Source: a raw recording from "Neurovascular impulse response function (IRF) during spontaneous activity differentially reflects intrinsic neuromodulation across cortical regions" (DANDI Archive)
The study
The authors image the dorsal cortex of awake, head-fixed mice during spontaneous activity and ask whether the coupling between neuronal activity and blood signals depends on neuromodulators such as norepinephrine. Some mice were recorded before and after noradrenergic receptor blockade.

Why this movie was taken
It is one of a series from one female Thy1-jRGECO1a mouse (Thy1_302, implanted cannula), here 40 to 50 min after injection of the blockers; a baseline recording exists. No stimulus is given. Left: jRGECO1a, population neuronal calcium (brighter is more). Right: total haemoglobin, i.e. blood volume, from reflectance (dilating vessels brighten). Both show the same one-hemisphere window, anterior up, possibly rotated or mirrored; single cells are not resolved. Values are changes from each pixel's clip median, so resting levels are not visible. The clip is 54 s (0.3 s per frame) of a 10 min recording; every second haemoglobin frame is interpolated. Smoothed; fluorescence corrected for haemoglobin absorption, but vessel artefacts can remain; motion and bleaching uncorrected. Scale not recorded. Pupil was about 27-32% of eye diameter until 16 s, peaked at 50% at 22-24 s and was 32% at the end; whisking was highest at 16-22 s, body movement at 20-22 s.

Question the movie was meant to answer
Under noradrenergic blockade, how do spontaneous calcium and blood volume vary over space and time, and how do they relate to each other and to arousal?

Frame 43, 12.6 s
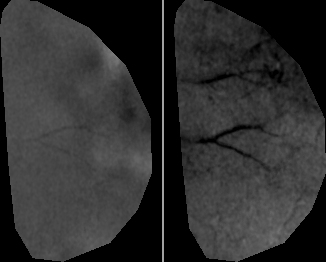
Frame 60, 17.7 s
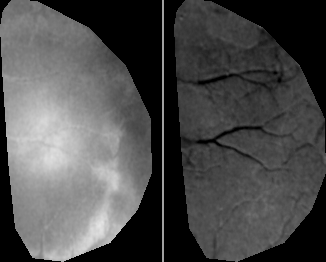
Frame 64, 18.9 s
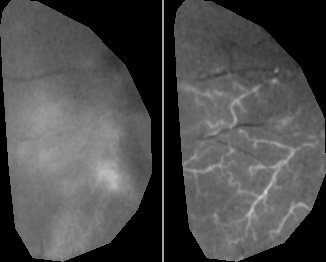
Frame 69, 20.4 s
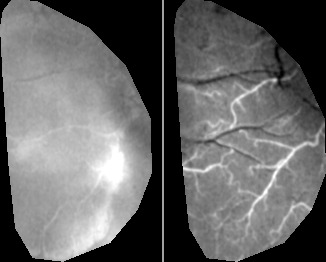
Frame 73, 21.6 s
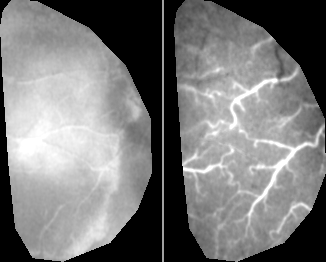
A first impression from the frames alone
Anterolateral and posterior populations see-saw: when one fires, the other is usually depressed. Seen: when the margin fires (9.0, 23.7, 29.1, 33.9, 46.2, 50.4 s), a posterior or posterolateral patch is below its surroundings. When the margin is silent, a posterior or posterolateral focus is often active (7.5, 10.8, 26.1, 27.9, 38.4, 41.4 s). Exceptions exist: at 16.5 and 47.7 s both are active. The notes treat these foci as separate events. Inference: this may be competition between orofacial or lateral sensory cortex and posterior, possibly visual, cortex, through thalamic switching or long-range inhibition. It could instead be two phases of one wave crossing the hemisphere.

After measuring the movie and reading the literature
Front-side and back cortex rarely see-saw
When the front-side edge of this mouse's cortex fired, the back was below its usual level in only 8 of 17 peaks, about what chance gives, so the apparent see-saw is not a rule; a weak opposition in calm moments of this one clip remains unexplained and was not seen in five other recordings.

The first reader saw the anterolateral margin and posterior cortex take turns and proposed competition. Two decisive tests, the full 10 min recording and silencing one region, cannot be run here. One test came out partly against my reading: with the 15-24 s arousal episode removed, margin and posterior calcium are weakly opposed (r=-0.16; -0.25 with the posterior leading by 0.3 s), beyond shift surrogates corrected for lag. It explains 2-6% of variance and does not extend to the posterolateral focus (+0.09).

The named frames are read largely correctly: the posterior disc is negative in 6 of 6 margin-firing frames (-1.1 to -3.3%), and a posterior or posterolateral focus is visible in 6 of 6 others, one of them weak. But they were selected. Across all margin peaks the posterior is below its median in 8 of 17, and in quiet 7 of 13 against a 54% base rate; quiet co-activation is at chance (5 frames against 5.2; 3 against 3.5). Over the clip raw r is +0.15 (posterior) and +0.31 (posterolateral), with 0 of 55 ROI pairs negative, although 64% are negative in quiet. 'Usually depressed' therefore fails.

Strong opposition appears once the hemisphere's mean or median is removed (-0.61, -0.48), the outcome the first reader named as refuting. Unlinked surrogates give -0.26, so subtraction makes part of it; the excess shows that the regions join different spatial patterns, not that one suppresses the other.

In 0 of 5 other movies was raw r significantly negative; the posterior was below zero at 16 of 56 margin peaks. Power is limited: an injected 0.6 SD per SD opposition was caught in 7 of 7 fields, 0.4 in 4, 0.2 in none. A strong see-saw is excluded; a weak one is not. Nothing links it to blockade.

Could processing produce it? Median subtraction per pixel leaves correlations unchanged but makes 'dark' relative. Keeping every third calcium frame hides fast waves, and a 54 s excerpt with one arousal episode sets the sign of the whole-clip value. Haemoglobin regression leaves the quiet value unchanged. Motion was not measured; margin texture scales with margin signal, which does not distinguish motion from vessel shadows.

Seen: selected alternating frames, chance peak counts, a weak quiet negative in one clip of one mouse. Untested: inhibition, thalamic switching, any drug effect. The record mentions no such alternation; the paper was unavailable. The nearest opened paper, PMC5648115, reports anterior-posterior anticorrelation after global regression under anaesthesia, absent awake. Only the weak, unreplicated quiet value could be new.

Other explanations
1. A weak real opposition between margin and posterior focus in low-arousal periods of this clip (about 15%, any mechanism; inhibition or thalamic switching cannot be tested here). For: the quiet-period measurements. Against: not for the posterolateral focus, 8 of 17 peaks, chance co-activation, 0 of 5 other movies (limited power).

2. Two phases of one travelling wave (about 5%). For: quiet posterior r is lowest when the posterior leads by 0.3 s. Against: no lagged positive peak above +0.09 in quiet for the posterior (posterolateral: +0.20 at 1.8 s); adjacent lateral cortex peaks at zero lag (r=0.52); no front in event averages. No phase map was made and waves faster than 0.3 s per frame cannot be resolved.

3. Blood-absorption residue (about 2%). Against: regressing local haemoglobin left quiet r=-0.16.

4. Motion or window-edge artefact (about 3%). Fine vessel-like texture in the margin tracks margin amplitude (r=0.84 with its absolute value). This fits fixed vessel shadows scaling with the signal, or motion; it does not separate them, and shift was not measured. Texture is unrelated to posterior signal (r=-0.07).

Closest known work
Nearest opened: PMC5648115 (Wright 2017; passages). Widefield GCaMP6 connectivity, global signal regressed, shows strong anterior-posterior anticorrelation at 0.4-4 Hz under anaesthesia, linked to propagating delta activity, and not in awake mice. Same: anterior-posterior opposition of calcium with the global signal removed. Differs: anaesthetised, seed maps over 7 mice, no receptor blockade; here awake, one clip, raw opposition weak and only in quiet. Left as new: at most that weak quiet-period value, unreplicated.

PMC4923135 (passages opened): global signal regression can introduce spurious negative correlations. Same statistics; human fMRI.

PMC10592480 (passages opened): awake mice, reciprocal initial- and sustained-rest state coefficients. Reciprocal states, not regions.

PMC11209646 (not opened, abstract): global voltage correlates with arousal; bears on the shared signal.

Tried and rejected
Tests the claim needs. 
- Full 10 min correlation: could not be run (54 s available). 
- Optogenetic silencing: cannot be run. 
- Phase map: not run; lags and event averages only. 
- Raw whole-clip correlation: came out against the see-saw. 
- Baseline comparison: no significant negative. 
- Quiet-period correlation: partly for it, posterior only.

Also tried. 
- High-pass filtering: r=+0.04. 
- Local contrast: -0.14 main, -0.19 baseline (p<0.001), +0.26 at 80-90 min; unstable and a subtraction. 
- In the same-mouse movies, 7% (baseline) and 29% (80-90 min) of ROI pairs were negative, down to -0.20. 
- Some blocks elsewhere reach r=-0.27, and margin seed maps -0.29, in Thy1_307, mostly against medial cortex, not the posterior focus. 
- Global regression was negative in all 6 other fields, below the shift null in 5. 
- Haemoglobin regression: quiet value unchanged; a first attempt failed on indexing.

